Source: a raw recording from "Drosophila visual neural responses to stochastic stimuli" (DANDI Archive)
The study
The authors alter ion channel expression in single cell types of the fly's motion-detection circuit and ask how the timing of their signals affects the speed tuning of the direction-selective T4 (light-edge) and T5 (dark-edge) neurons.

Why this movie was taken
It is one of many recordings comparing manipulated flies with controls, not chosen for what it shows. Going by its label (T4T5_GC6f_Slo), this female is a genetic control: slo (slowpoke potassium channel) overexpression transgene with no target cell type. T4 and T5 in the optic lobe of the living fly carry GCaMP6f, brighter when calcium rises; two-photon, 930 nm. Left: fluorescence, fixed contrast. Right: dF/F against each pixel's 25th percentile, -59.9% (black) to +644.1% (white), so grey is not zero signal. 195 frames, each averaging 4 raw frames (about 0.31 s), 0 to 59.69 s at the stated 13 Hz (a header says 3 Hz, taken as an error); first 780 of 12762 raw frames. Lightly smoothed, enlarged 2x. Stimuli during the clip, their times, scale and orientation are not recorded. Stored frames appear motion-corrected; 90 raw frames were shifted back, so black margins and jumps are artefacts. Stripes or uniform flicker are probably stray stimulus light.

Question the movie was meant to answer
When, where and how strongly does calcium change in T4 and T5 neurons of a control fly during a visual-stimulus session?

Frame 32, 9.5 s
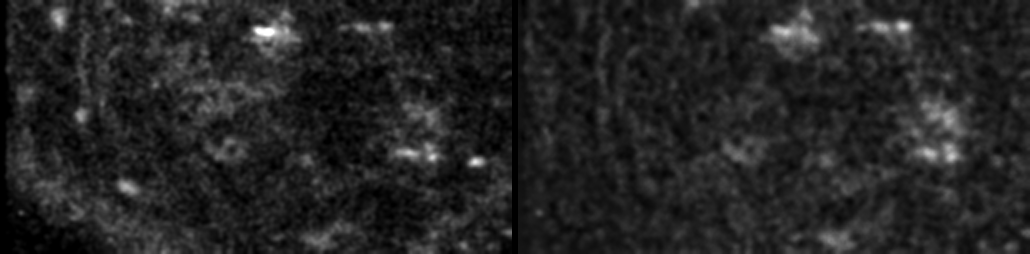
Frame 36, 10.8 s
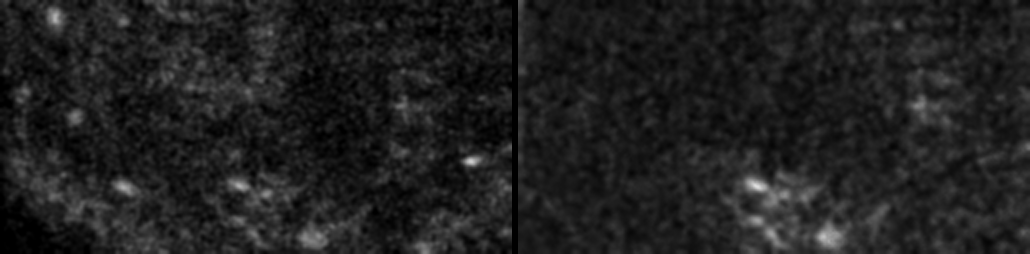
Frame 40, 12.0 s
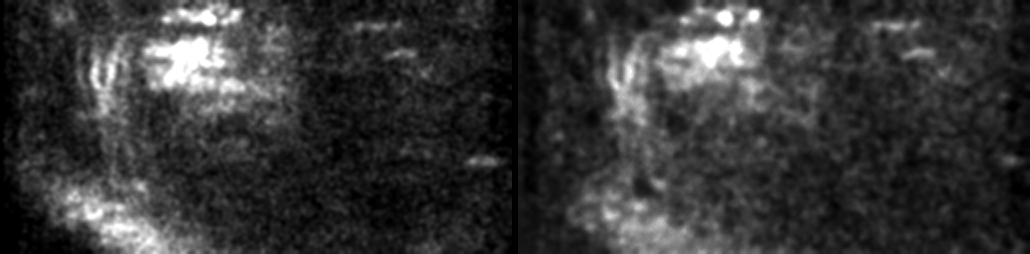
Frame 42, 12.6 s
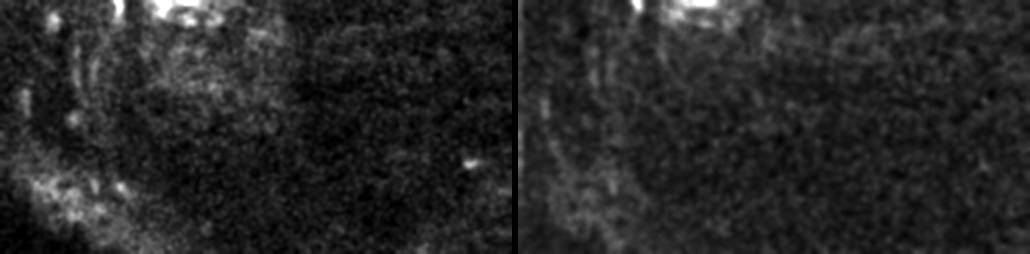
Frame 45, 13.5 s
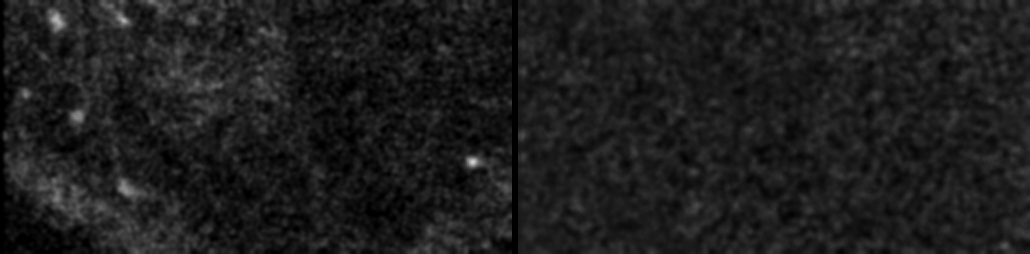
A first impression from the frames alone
The 48 s repeat is selective: the sweep returns, but the strong activity that preceded it does not. Seen: the lower arbor and upper cluster at 59.1 and 59.7 s closely match those at 11.1 and 11.7 s. The upper-margin patch at 8.3 s has no clear counterpart at 56.0 s. The upper-margin patches and separate neuropil region that were several times baseline at 9.5 to 10.2 s are essentially absent in their counterpart period (57.2 to 57.8 s), apart from a small patch and fibre. The separate region is also weaker at 59.7 than at 11.7 s. Inference: the early activity may have been a first-presentation response that adapted, may have come from a stimulus component that differed, or may have been lost through depth drift. Drift could explain the separate region, whose neighbouring steady profile is dimmer. It explains less well the loss of patches close to a cluster that returns nearly intact.

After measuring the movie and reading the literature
Main sweep repeats; activity before it mostly does not
In one fly (one repeat), the main wave of activity in motion-detecting neurons returned about 48 seconds later almost unchanged while the patches that lit up just before it were much weaker; five other flies give mixed results, so a general first-time effect is not established and the cause is unknown.

What cannot be tested comes first: there is one repeat in one fly, no stimulus log and no record of eye, body or arousal state. The cause is therefore open.

What is seen: T4 and T5 neurons signal moving edges. A wave of calcium activity climbs the field at about 11-12.6 s, and a matching wave starts at 59 s. Patches active just before the first wave are much weaker before the second: all five regions named by the first reader fall to 0.10-0.24 of their first size, and strongly active voxels from 4520 to 213. The sweep in the lower arbor falls only from 2.62 to 2.51; map correlation is 0.90 for the sweep and 0.38 for the early window. The loss is not universal: two lower patches keep about half, and two other regions rise. The clip ends before the upper margin's second sweep.

Is the stimulus the same? All six movies share a 48 s brightness cycle with similar sweep times, so probably yes, though brightness cannot show direction or pattern.

Is this first-presentation adaptation? The evidence is mixed. By strongest pixels, four of six flies fall and two rise; by voxel count three fall, one is flat and two rise. All four controls fall at least slightly and both RNAi flies rise, and in a wider, partly sweep-contaminated window the first pass is larger in six of six. These results go against pure chance variability and keep adaptation open at about 20%. The middle upper patch still responds strongly at 33.5 and 45.8 s, which argues against general fatigue or loss of focus there. The right patch and separate region stay weak after the first sweep, and two bright spots dim late, so a small depth change may contribute (17%). A different stimulus component remains possible (12%).

Could processing have produced it? Averaging four raw frames and fixed display scaling apply equally to both passes and the sweep returns, so hardly. Dropped field affects frames 37-38, outside the early window. A single imaging plane could miss shifted tissue, and the 60 s excerpt prevents seeing later cycles.

My preferred reading, at about 45%, is shared repeat-to-repeat variability of weaker responses. The nearest opened paper, PMC9651947, reports such variability, including complete failures, in visual projection neurons. What is left as new is that the main T4/T5 sweep is spared, seen once. The source paper could not be opened and its record is silent. The full recording lasts about 980 s at 13 Hz; if the cycle continues, later repeats would decide.

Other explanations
1. First-presentation response that adapts: about 20%. For: items (b)-(d) above; upper-margin right and the separate region never regain early strength after the first sweep (later peaks at most 0.60 and 0.59). Against: 2 of 5 other flies rise, 1 is flat by count (these two are RNAi flies, so genotype is confounded and untestable with 4 versus 2); middle upper-margin patch still reaches 3.62 at about 33.5 s and 1.66 at about 45.8 s, though to other edges. Decisive test, later cycles, not available.
2. Depth or focus change: about 17%, chiefly the separate region. For: neighbouring bright spot s4 falls from roughly 690-840 to 490-505 late, s3 also falls, while left spots recover; split-half correlation in the separate box is 0.76 within 3-7.5 s against 0.68 to 52.5-55.5 s (0.71 within the latter). Against: resting brightness there is similar (112 at 3-7.5 s, 106 at 53-55.5 s); upper-margin box 0.85 within against 0.79-0.81 across; middle patch responsive 10-12 s earlier. 
3. Different stimulus component: about 12%. For: no log; brightness cannot show direction or pattern, and the main movie's own brightness trace is contaminated by calcium. Against: shared 48 s cycle in six movies. 
4. Display, averaging or shift artefact: under 5%.

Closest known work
Nearest: PMC9651947 (opened). In Drosophila optic glomeruli, identical stimuli gave large trial-to-trial variability, many glomeruli failing altogether on some trials, with a gain shared across glomeruli and weakly linked to walking. Same: coherent near-failure on one pass. Differs: visual projection neurons, 30 trials; here T4/T5, one repeat, and the main sweep is spared. What is left as new is only that split within one T4/T5 recording, seen once.
PMC10103069 (opened): spontaneous retinal saccades activate HS/VS cells when a grating is visible, weakly and with opposite sign in dark or uniform light. A possible source; no T4/T5 imaging in passages read, no eye tracking here.
PMC4443275 (opened): adaptation and octopamine interact in blowfly H1. Differs: downstream neuron, continuous adapting motion.
PMC10522332 (opened): early direction-selective cells including T4 and T5 show no reduction on the timescale of the behaviour (seconds, gratings); it does not test 48 s repeats.
PMC8769539 and PMC13211874 (opened): T4/T5 edge responses averaged over repetitions; no first-versus-second comparison in passages read.
Searches found no direct report of T4/T5 first-presentation loss.

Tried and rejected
Whole-window top-3% comparison to 10.8 s: the sweep enters early in rec_15983036 and others, so it was repeated with shorter windows, two lags, separate pixel choice per pass and a quiet-window control. First depth comparison used references containing the tested frames; replaced by split halves. The main movie's dark-pixel trace is contaminated by calcium and its corner is too noisy, so the brightness cycle rests on other movies. Event list truncated, replaced by counts. Eye-movement gating: off-sweep activity is absent in the main movie's bright steady periods (0 voxels), but rec_15983202 and rec_15983211 show patches then, so it was not kept as a lead. Masks were drawn by hand, so counts compare within movies only.

